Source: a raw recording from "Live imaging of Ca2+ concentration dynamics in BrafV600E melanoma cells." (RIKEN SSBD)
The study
The authors ask what triggers Ca2+ transients in mouse tumour cells, which they use as a proxy for prostaglandin E2 (PGE2) secretion. The collection includes intravital movies of tumours with different genotypes or host treatments, for example parental cells and clodronate-treated hosts.

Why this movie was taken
It is one recording of the Ptger1-knockout condition (no PGE2 receptor EP1). BrafV600E melanoma cells expressing GCaMP6s form a subcutaneous tumour, imaged by two-photon microscopy (930 nm) in a skin flap of an anaesthetised mouse. Green: GCaMP6s, brighter when cytosolic Ca2+ rises; steady brightness can also reflect expression or autofluorescence. Blue: second-harmonic signal, mainly collagen. Channel identities are inferred. No stimulus or drug is recorded; tumour age is not recorded. One field, 0.828 µm per pixel (about 424 µm wide), maximum projection of 3 planes 5 µm apart, 21 frames, one every 60 s, 0 to 1203 s. Events shorter than a minute can be missed or appear in one frame only. There is no motion correction, so shifts, streaks or focus changes can come from the animal. Contrast is set for this movie alone, so brightness cannot be compared between movies.

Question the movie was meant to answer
Does GCaMP6s brightness change in individual Ptger1-knockout tumour cells over 20 min without a recorded stimulus and, if so, where, how often and for how long?

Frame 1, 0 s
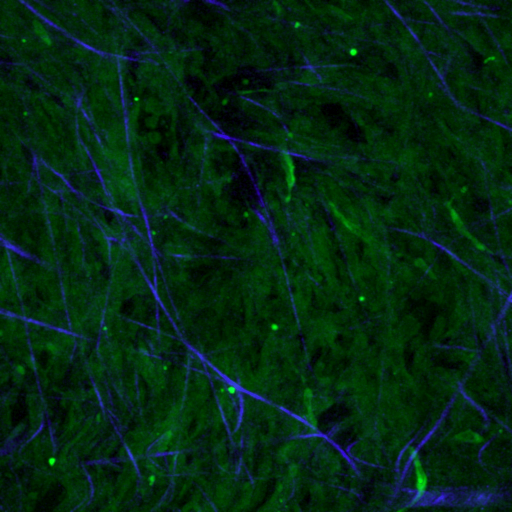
The tumour is a dense sheet of BrafV600E melanoma cells lacking EP1, threaded by collagen fibres that the second-harmonic signal picks out. In other systems, PGE2 binding to EP1 raises cytosolic Ca2+, and Ca2+ helps cPLA2 release the arachidonic acid from which COX enzymes make more PGE2. Tumour cells could therefore excite themselves or their neighbours through this receptor. Removing EP1 tests whether spontaneous Ca2+ transients need that loop or can arise from other inputs, such as other Ca2+-mobilising receptors or mechanical strain.

At the start most tumour cells are probably near resting Ca2+, since GCaMP6s is dim and fairly even across the packed, often elongated cells. A few isolated spindle-shaped cells, some about 40 µm long, stand out, including one just below a collagen crossing in the close-up. They may be caught in a Ca2+ rise, or may simply express more sensor; only a later fall in brightness would favour a transient. The scattered compact round bodies, roughly 5 µm across, are small for whole melanoma cells and could be cell fragments, dying cells or autofluorescent material. Dark gaps probably hold host cells, vessels or matrix without sensor. The bright cells are scattered rather than clustered, so this frame gives no sign of a coordinated wave.

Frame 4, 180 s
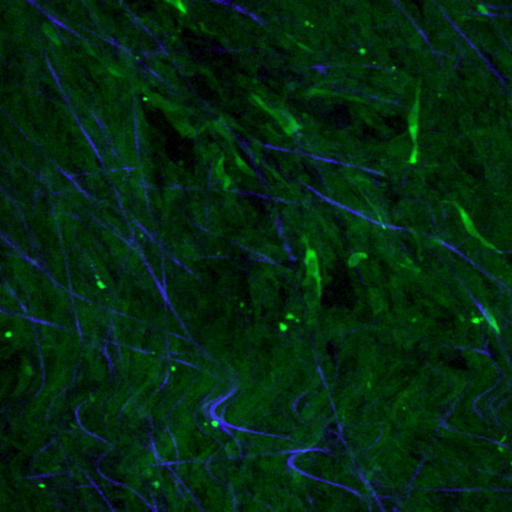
Individual melanoma cells are firing separate Ca2+ transients without EP1, so this receptor is not strictly required for them. The clearest lies in the middle of the tumour, right of the round body that serves as a landmark: a spindle-shaped cell is bright only at 60 s, while the collagen fork below stays in place through 120 s, arguing against a simple focus shift. At 120 s two cells brighten about 50 µm apart: one about 50 µm long, dimmer but still visible at 180 s, and an arched cell above it that is dark again by 180 s. The GCaMP6s-bright cell at the lower edge fades to background over three minutes, favouring a transient over high expression there. The spindle cell at the right edge stays bright and brightens somewhat, so a sustained rise is likely, although more sensor remains possible.

By 180 s several cells in the upper tumour are bright, but the fibres around them differ from those at 120 s, so a plane shift makes this apparent increase less secure. The firing sites are scattered, without a travelling front. Probable triggers are other Ca2+-mobilising receptors or mechanical strain; these frames cannot separate them.

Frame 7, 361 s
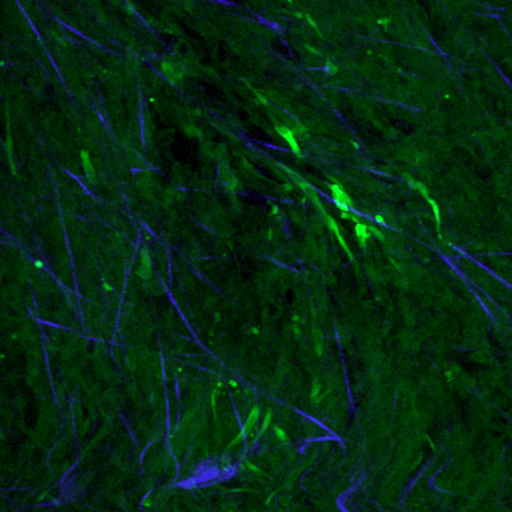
Melanoma cells lacking EP1 can fire repeatedly, and some now light up as neighbours. The arched cell in the middle, its nucleus darker than its cytosol, was bright at 120 s and dark at 180 s, and is bright again at 241 s with the same shape and place. The fibres match between 180 and 241 s, so this is probably a second Ca2+ rise in one cell, about two minutes after the first; it has faded by 301 s. A polygonal cell above the dark gap in the upper tumour brightens by 241 s, is slightly dimmer at 301 s and faint by 361 s while a nearby round body stays in view, which fits a rise within a minute and recovery over about two.

The right-edge spindle, bright since the start, falls to background by 301 s while the adjoining fibre holds its place. That rise lasted at least four minutes, so it was a Ca2+ signal rather than high expression.

At 301 s a compact cell against a collagen fibre and its neighbour become bright. Both persist to 361 s, when an adjacent spindle cell joins them. A shared paracrine signal, such as ATP, or strain along the fibre could explain this, but so could tissue entering focus. Cells appearing low in the field at 361 s arrive with a new collagen bundle, so plane shift is likelier there.

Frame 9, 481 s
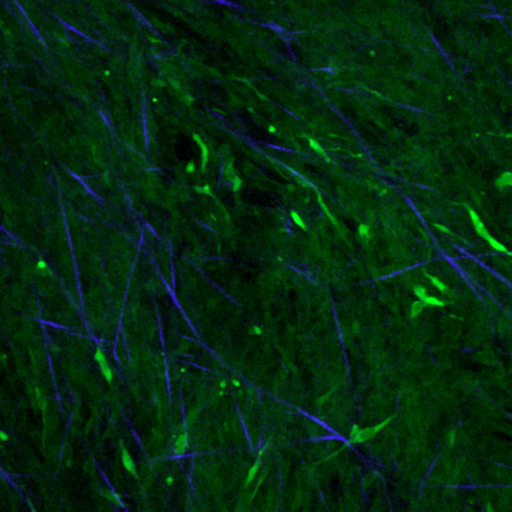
Tumour cells lacking EP1 keep firing at new sites, mostly one cell at a time, and one earlier cell probably fires again. On the left, a spindle cell about 40 µm long lights up between collagen fibres only at 421 s. At 481 s it is dark and a second cell, about 65 µm away, is bright. The fibres between them hold their places, so two separate transients fit better than focus drift, and the distance is far too large for one crawling cell in a minute. A branched cell at the lower collagen crossing also brightens only at 481 s.

The long spindle beside the right-hand fork, bright at 481 s, has the same hooked tip, tilt and site as the right-edge cell that was bright until 241 s and dark from 301 to 421 s. A second Ca2+ rise in one cell fits, so this cell can refill its stores or reopen entry within about four minutes. Several small cells beside the upper dark gap are also bright by 481 s.

The compact cell of the earlier neighbouring group is gone by 481 s, but its fibre also leaves view, so recovery is uncertain there. Its neighbour persists, dimmer. A new cluster below the fork is bright at 421 and 481 s, probably through a locally shared trigger; nothing shows a spreading wave.

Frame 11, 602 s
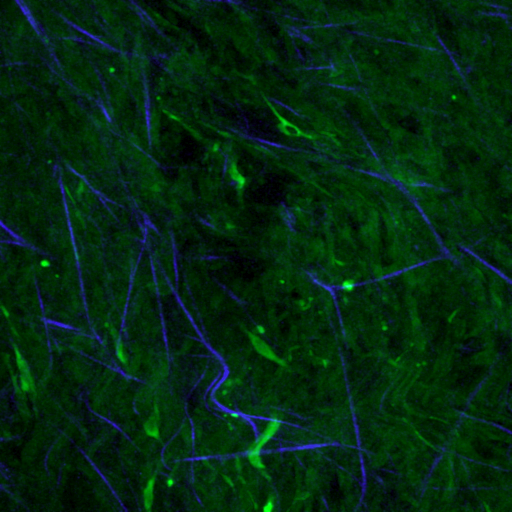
Many of the EP1-lacking tumour cells that were firing have returned toward resting Ca2+, while others have begun, so activity moves between cells without depending on this receptor. The small spindle cell beside the central collagen tuft is bright at 481 s, dimmer at 541 s and lost by 602 s with the tuft still in view. The long spindle near the right-hand fork follows the same course, ending its second bright period. GCaMP6s itself relaxes within seconds, so such slow fading probably means prolonged or repeated Ca2+ entry or release before pumps (SERCA, PMCA) clear it. The branched cell at the lower crossing is faster, gone by 541 s. By contrast, a small cell beside the upper dark gap, dim at 301 s, stays bright at 541 and 602 s against its own short fibre, so its rise looks sustained.

The cluster below the fork is dark by 541 s, consistent with a shared trigger ending, although tissue motion weakens this case. By 602 s, a spindle cell about 45 µm long is bright beside the central round body, a landmark also visible at 481 s, and a process-bearing cell with a dark nucleus appears in the upper tumour. The sharp collagen bend is probably scan-time motion, so focus shift may explain some losses.

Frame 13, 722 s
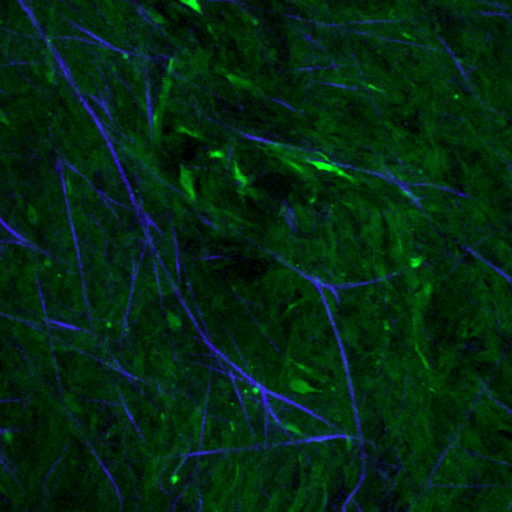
Tumour cells without EP1 still start and end Ca2+ rises within one or two minutes, and several now do so close together. The clearest is a branched cell at the outer end of the right-hand collagen arm: it is dark at 602 s, bright through its processes at 662 s, and reduced to a compact bright part at 722 s with the arm still in view. Thin processes have much membrane per volume, so PMCA may clear them first, although a small focus change could also hide them.

In the upper tumour, a cell lying along a collagen strand lights up only at 722 s. Around the nearby dark gap, one cell stays bright throughout, so its rise may be sustained, and at least three others are bright at 722 s. A local paracrine signal or shared strain is plausible; no wave is resolved.

The spindle beside the central round body dims by 662 s and is gone by 722 s, but that body fades too, so focus shift may explain this loss.

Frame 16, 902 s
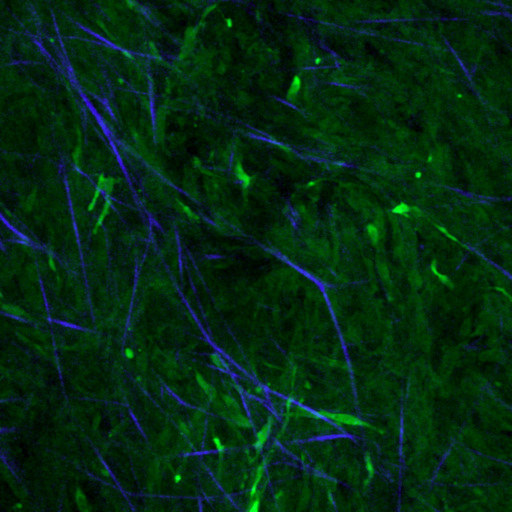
Tumour cells lacking EP1 keep passing through brief, staggered Ca2+ rises, most of them grouped at 782 s. Around the upper dark gap, several cells are bright together at 782 s, some already active a minute before, and most are dim by 842 s while the fibres beside them stay in view. One gap cell remains bright to 902 s, so durations differ between close neighbours, and a shared local trigger would have to act unequally. The upper cell along the collagen strand is dark by 782 s.

Around the lower crossing, activity shifts from one cell to several neighbours. A spindle cell lying across the main fibre is bright at 782 s, dimmer at 842 s and nearly lost by 902 s, while the crossing stays in view. Neighbours to its left brighten moderately by 842 s and several persist to 902 s, when a long spindle farther along the fibre joins them. Locally released ATP or shared strain could recruit them in turn, but sampling each minute cannot show spread.

Near the upper fork, a branched cell and a long cell are bright only at 782 s. Movement makes these less secure: at 842 s one fibre appears both straight and bent, as expected when projected planes catch different moments.

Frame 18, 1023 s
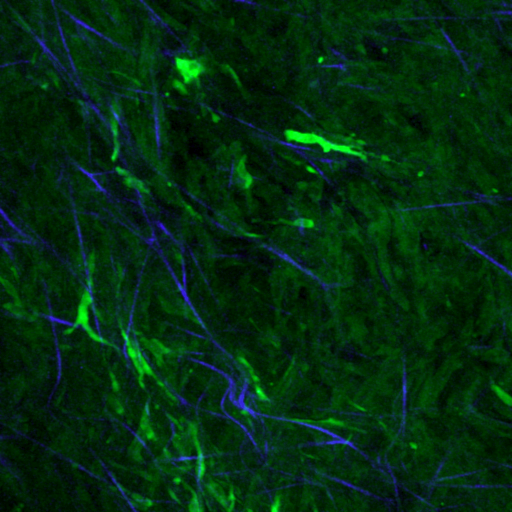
Tumour cells lacking EP1 produce some of this movie's strongest Ca2+ rises by 1023 s, one of them probably a repeat. The polygonal cell above the upper dark gap, bright at 241 to 301 s and dark from 421 s, is bright again with the same outline and place beside the same small round body. A second rise some 13 minutes after the first argues that this cell stayed alive and excitable without EP1.

Along the upper collagen strand, an elongated cell about 65 µm long is only faintly outlined at 962 s, then bright along its whole body at 1023 s. This suggests Ca2+ rising throughout the cytosol, probably by store release with or without entry, although the strand shifts slightly. On the left, a branched cell beside a fibre that stays in view also becomes bright only at 1023 s, together with spindle neighbours about 45 µm away, and the bright area there rises more than fourfold. ATP or another local signal, or shared strain, could recruit them, but order within the minute is unresolved.

The two-pronged cell on the left is nearly dark by 962 s beside a persistent collagen fork. A compact cell on the right dims, then disappears by 1023 s, while its neighbouring round body remains. The long-lasting cell beside the gap remains visible, slightly dimmer.

Around the lower crossing, cells and collagen bend together at 962 s, so motion makes apparent recruitment there insecure.

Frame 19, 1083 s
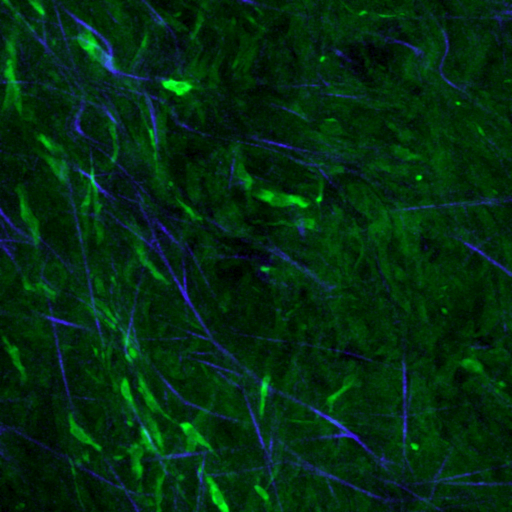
EP1-lacking tumour cells are now bright in greater number than at any earlier moment, mostly among the left-hand fibres, as single rises elsewhere begin and end. On the left, the branched cell goes dark while its adjoining fibre remains, favouring recovery within a minute. Several moderately bright spindle cells appear around collagen that stays in view nearby, so they are probably newly active cells rather than a new plane. Shared ATP or strain could recruit them.

In the middle of the tumour, a cell about 45 µm long with a darker, probably nuclear, centre becomes bright between two dimming cells. Both neighbours hold their places, which favours a true rise over focus drift. The strongly bright cell on the upper strand is gone. It is unlikely to have crawled nearly 60 µm to the new site in a minute; rapid Ca2+ clearance or, because the strand shifts, loss of focus is likelier.

The polygonal cell above the dark gap is probably still active, since a bright cell with a dark nucleus remains beside its site. Its outline is flattened and displaced where fibres bend, as scan-time motion would produce, so identity is less secure there.

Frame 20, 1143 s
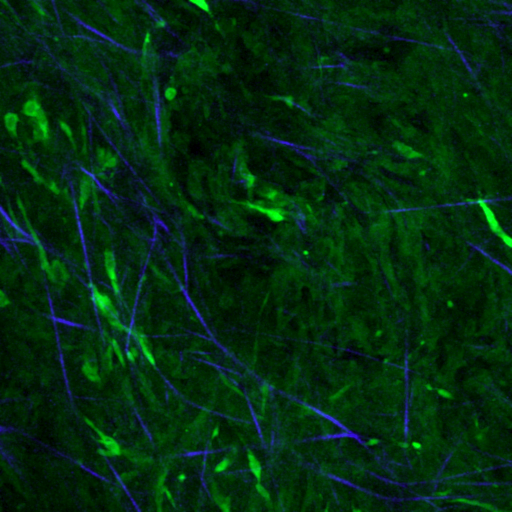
EP1-lacking tumour cells still generate strong rises nearly 20 min into the recording, and one is probably a third episode in the same cell. An elongated cell at the right edge of the field, at least 45 µm long, is dark through 1083 s and bright along its visible length at 1143 s. It has the site, tilt and outline of the right-edge spindle that was bright until 241 s and again at 481 to 541 s. The collagen fibre at its tip and another below stay in view, favouring a true rise, probably store release, entry or both. No neighbour joins it, so the repeat looks driven by the cell itself or by a very local input, with no sign of recruitment.

Other cells recover over the same minute: along the lower main fibre, a spindle against the fibre and a short branched cell both dim while the collagen holds its place. On the left, several cells along a persistent fibre brighten together, consistent with shared ATP or strain.

Beside the upper dark gap, a small round profile replaces the bright cell. Nearby bent fibres also straighten or vanish, so a changed plane is likelier than cell rounding. The displaced central cell is similarly uncertain.

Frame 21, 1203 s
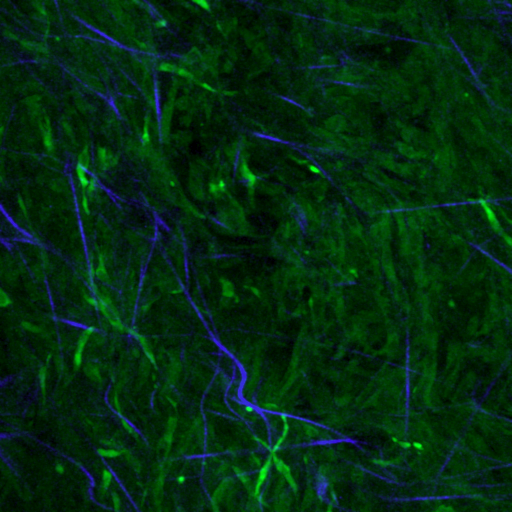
Tumour cells without EP1 are still starting and ending Ca2+ rises at the end of the recording. The strongly active cell at the right edge is already dimmer along its length, while the fibre at its tip holds its place, so Ca2+ is probably being cleared over a minute or more. The cells along the persistent left fibre dim together but keep their outlines, supporting shared recovery more than loss of focus.

A spindle cell about 35 µm long becomes bright at the end of a nearby short fibre, which has moved only slightly. Above the dark gap, an elongated profile about 65 µm long, possibly two cells in line, also lights up, but the neighbouring round profile vanishes, so focus shift remains possible. The crossed processes near the sharply bent fork are similarly insecure.

Over 20 min, activity is scattered and mostly lasts one to three frames, with local groups and a late surge among the left-hand fibres. Three cells probably fire more than once, and one cell beside the dark gap stays bright from 481 s to the end. EP1 is therefore not essential for single, repeated or sustained rises; without matched controls, this movie cannot show whether it changes their frequency.

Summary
BrafV600E melanoma cells lacking EP1 form a packed sheet among collagen fibres. Most stay near resting Ca2+ while scattered cells show transient rises. At 0 s only a few spindle cells stand out. By 60 to 120 s, separate cells brighten and fade, and this continues to 1203 s. Clear examples include a left-hand spindle at 421 s and a branched cell at 662 s. Three cells probably fire more than once at the same site with the same outline: an arched cell (120 and 241 s), a polygonal cell above the upper dark gap (241 to 301 and 1023 s) and the right-edge spindle (0 to 241, 481 to 541 and 1143 to 1203 s). Groups also light up together: below the right-hand fork at 421 to 481 s, around the dark gap at 722 to 782 s, and among the left-hand fibres from 1023 s. That last surge brings the number of bright profiles to its maximum at 1083 to 1143 s. No travelling wave is resolved.

Each rise probably reflects store release, entry or both, followed by clearance through SERCA and PMCA. Other receptors, ATP or mechanical strain could be the trigger; none was tested. If Ca2+ transients are linked to PGE2 release, these cells could still secrete it, but the movie does not measure secretion. In MDCK epithelium, only about a tenth of Ca2+ transients were followed by detectable PGE2-dependent signalling in neighbours (PMC10945702).

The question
Partly answered. Individual knockout cells do change GCaMP6s brightness without a recorded stimulus. The best evidence comes where collagen holds its place, as for the right-edge spindle falling dark at 301 s and rising at 481 and 1143 s, the arched cell at 180 to 241 s, and the left-hand group from 1023 s. Events are scattered through the tumour, with occasional local groups, and new ones appear in most intervals. Most are seen in one to three frames, so they last less than about four minutes; the right-edge spindle is first bright for at least four, and one gap cell for at least 12. Parental tumours in the same collection, sampled every 6 s, also fire spontaneously, with rises lasting about 50 s at half height, so brief events are probably missed here. A rate per cell cannot be given, because tissue motion and plane shifts mimic some events. Contrast and sampling differ between movies, so EP1's effect on frequency remains unanswered.

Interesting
The right-edge spindle is bright in three separate periods, dark between them for about four and ten minutes, with no neighbour sharing its last one. Some cells may be intrinsically excitable or sit beside a repeating local input. Confidence is moderate to high that it is one cell and low about the cause. Faster imaging with blockers of store release or store-operated entry could test this.

Left-hand cells become active together from 1023 s, around fibres that were present but bare of bright cells at 722 s, and those along one fibre dim together by 1203 s while keeping their outlines. They may share ATP or strain along the matrix. Confidence is moderate for the grouping and low for the cause. Faster volumetric imaging with apyrase, P2 receptor blockade or Piezo1 inhibition could test this.

A small cell beside the upper dark gap, dim at 301 s, stays bright in every frame from 481 to 1203 s while the short fibre next to it holds its place. This favours a sustained Ca2+ rise over high sensor expression, perhaps near a vessel or host cells, although a small depth change is possible. Confidence is moderate. A Ca2+-independent reference protein and a vessel label would help.

Small round bodies, including one by the main lower fibre, are visible in many frames while nearby cells come and go. They may be dying-cell fragments with high Ca2+, or autofluorescent debris. Confidence is moderate that they differ from the transient cells and low about their identity. Annexin V labelling and imaging of sensor-free tumours could separate these.

